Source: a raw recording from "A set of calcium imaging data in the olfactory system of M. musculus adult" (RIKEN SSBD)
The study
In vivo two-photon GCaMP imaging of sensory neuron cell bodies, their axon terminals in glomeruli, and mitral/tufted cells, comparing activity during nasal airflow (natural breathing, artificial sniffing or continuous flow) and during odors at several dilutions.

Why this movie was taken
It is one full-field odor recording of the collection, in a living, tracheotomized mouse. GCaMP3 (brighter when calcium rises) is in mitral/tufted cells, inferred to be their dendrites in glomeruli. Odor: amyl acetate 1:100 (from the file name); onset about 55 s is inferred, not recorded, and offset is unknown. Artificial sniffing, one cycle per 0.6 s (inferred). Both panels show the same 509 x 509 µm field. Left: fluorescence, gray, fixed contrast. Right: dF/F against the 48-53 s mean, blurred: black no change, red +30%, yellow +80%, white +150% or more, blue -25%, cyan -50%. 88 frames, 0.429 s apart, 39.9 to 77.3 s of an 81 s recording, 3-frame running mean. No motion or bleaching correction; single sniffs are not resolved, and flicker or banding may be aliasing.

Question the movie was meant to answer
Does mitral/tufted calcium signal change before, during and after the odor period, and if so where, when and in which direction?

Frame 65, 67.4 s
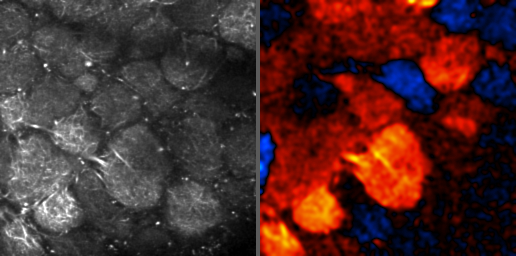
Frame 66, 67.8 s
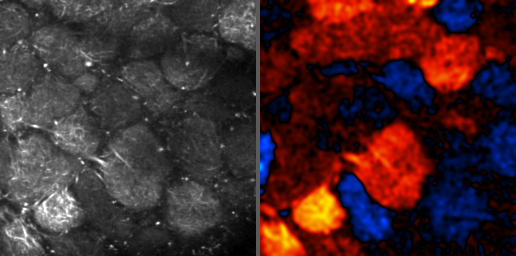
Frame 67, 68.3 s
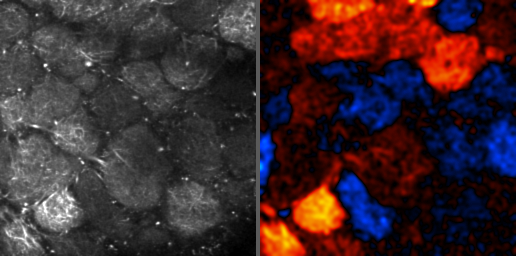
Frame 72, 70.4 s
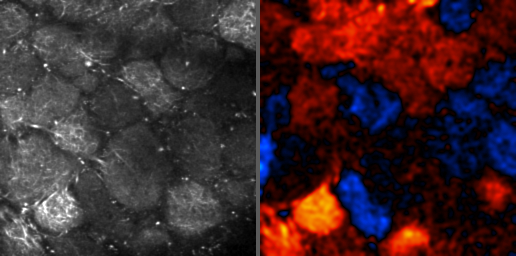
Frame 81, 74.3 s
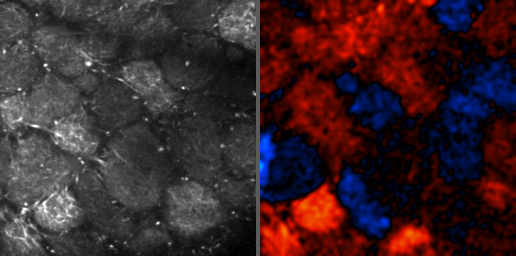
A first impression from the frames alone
Two neighbouring glomeruli hardly notice odor offset and stay active about 10 s longer. Seen: while the adjacent central glomerulus loses its calcium within about 1 s (67.4-68.3 s), the bottom glomerulus stays near +60% to 70.4 s and is still about +25% at 76.4 s; the corner one also remains raised at the end. GCaMP3 decay is far faster, so calcium entry must continue. Inference: candidates are a high-affinity receptor still seeing residual odor, slowly terminating receptor transduction, or self-sustaining excitation within the glomerulus. The corner glomerulus joined late at onset, so high affinity alone does not explain both.

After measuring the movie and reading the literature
Two glomeruli keep an odor rhythm after offset
After amyl acetate apparently ends, most responding glomeruli quieten within about a second, but two neighbours in one mouse stay active for 8 to 10 seconds in all three repeats and keep pulsing with the timing seen during odor, probably because a little odor is still being sniffed in.

The decisive test of cause is missing: no odor sensor, dilution series, receptor-axon movie or second animal was available, and stimulus times are inferred. What follows is seen in one field, in three recordings.

Mitral and tufted dendrites in most glomeruli active late in odor lose their calcium signal together near 67.5-68 s; the large central glomerulus is at baseline by 69 s. Two lower-left neighbours do not. The bottom one half-decays near 76 s and the corner one near 75 s, in 3 of 3 recordings, and both are still raised when the clip ends. Drift, repeated frames, clipping and spread light do not explain it, and a 3-frame mean cannot make an 8 s tail. The observation is confirmed, with limits: the bottom glomerulus rises slightly at offset, and other places are also active late.

Sniffs are not resolved, but they alias to a 0.66 Hz ripple. After offset it vanishes from the central glomerulus and stays strong in the persistent two, so they are still driven or gated sniff by sniff. This argues against indicator lag and purely self-sustained firing.

Odor shifts the ripple by about 130 degrees from its clean-air phase in both glomeruli. After offset the phase does not return, in 2 of 2 glomeruli and 3 of 3 trials, up to 76.5 s. Placing a clean-air ripple on the same slow curve did not reproduce this. Field-wide, retention follows remaining activity: 19 of 19 shifted blocks above +0.2, 9 of 11 in between, 6 of 15 below +0.05. So it is not special to these two, and those six nearly silent blocks count against a clean rule.

I favour residual odor reaching sensitive inputs, at about 55%. The bottom glomerulus fits: early onset and sigmoid fall, though its lead is smaller than one frame. The corner fits poorly: it rises among the last. Across blocks, onset and offset times do not show the predicted inverse relation. Slow receptor shut-off, or circuit persistence with sniff-timed inhibition, remains possible, because activity level itself might set the phase. The first reader's claim of continuing calcium entry is supported; none of the proposed causes is established.

The nearest paper I opened reports transient OFF responses of juxtaglomerular cells to isoamyl acetate (PMC3578271). Odor afterimages are already known by title (PMC3761593), but that paper and the probable source were unreadable. What is left as possibly new is the retained phase, not the persistence. The effect is repeatable in this field and probably ordinary; an odor sensor would settle most of it.

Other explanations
1. Slow receptor or transduction shut-off: about 20%. For: receptor-specific prolonged responses exist in Drosophila (PMC4735300), and corner's late onset is no obstacle. Against: tonic drive plus unchanged clean-air modulation predicts return to clean-air phase; P and corner did not return in 3 of 3 trials. Not excluded: activity level itself, or sniff-timed inhibition, may set the phase, as retention follows remaining activity.

2. Bulb circuit persistence or release from inhibition: about 20%. For: P rises at offset, and other glomeruli rebound at 68-72 s. Against: purely self-sustained firing predicts no ripple. Circuit amplification of airflow or residual odor input is untested.

3. Indicator, motion, spread light or display artefact: under 5%. Against: fast neighbours, sharp borders, no drift, 3 of 3 recordings.

4. Changed sniffing after odor: under 5%. Against: glomerulus (240,20) keeps ripple amplitude 0.032-0.044 and stable phase relative to a second glomerulus. No breathing trace confirms this.

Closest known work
Nearest opened: PMC3578271 (passages): mouse juxtaglomerular cells with OFF responses to isoamyl acetate. Same: offset-related calcium activity in the glomerular layer. Differs: transient responses of single cells at offset, not glomeruli staying on. Left as new relative to it: the maintained activity and its retained odor phase.

- PMC3761593 (Patterson et al. 2013, odor afterimage): not readable; title seen through PMC4672005 (opened at passages). By title, bulb odor activity persists after odor. Whether it shows glomeruli or sniff phase is unknown to me.
- PMC6397952 (opened at passages): mitral/tufted cells report concentration steps up or down; nearer to the ON/OFF glomerulus.
- PMC11908152 (opened at passages): non-monotonic mitral/tufted glomeruli with high-affinity input; bears on washout; no offset passage found.
- PMC4735300 (opened at passages): prolonged receptor responses, Drosophila.
- PMC7378796 (opened at passages): sniff-locking; no post-odor test seen.
- PMC3610170 (opened at passages): sniff bursts can produce apparent offset responses.
- PMC8127944, PMC4585128, PMC4083347 (opened): no matching passage found.

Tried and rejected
- Onset order as a general predictor of offset order: wrong sign or near zero.
- Phase retention as unique to the persistent glomeruli: rejected.
- Clean-air ripple placed on P's smoothed curve, to see whether trend, level or short windows fake the phase: simulated phase stayed at -131 to -135 deg in odor and post windows (reference 240,20), whereas measured P is about 0 to +12.
- Exponential tail for P: poor fit.
- Drift, repeated frames, clipping, spread light.
- ON/OFF glomerulus as phase test: no usable ripple before odor or at plateau.

Processing: the 3-frame mean blurs onset by about 1 s and cuts the 0.66 Hz ripple to roughly a fifth (calculated), but neither creates an 8 s tail in two glomeruli nor a phase change. Aliasing reverses phase direction, so only equality and size of shifts are used. Display gamma was undone approximately. The excerpt stops at 77.3 s, so recovery is not seen.

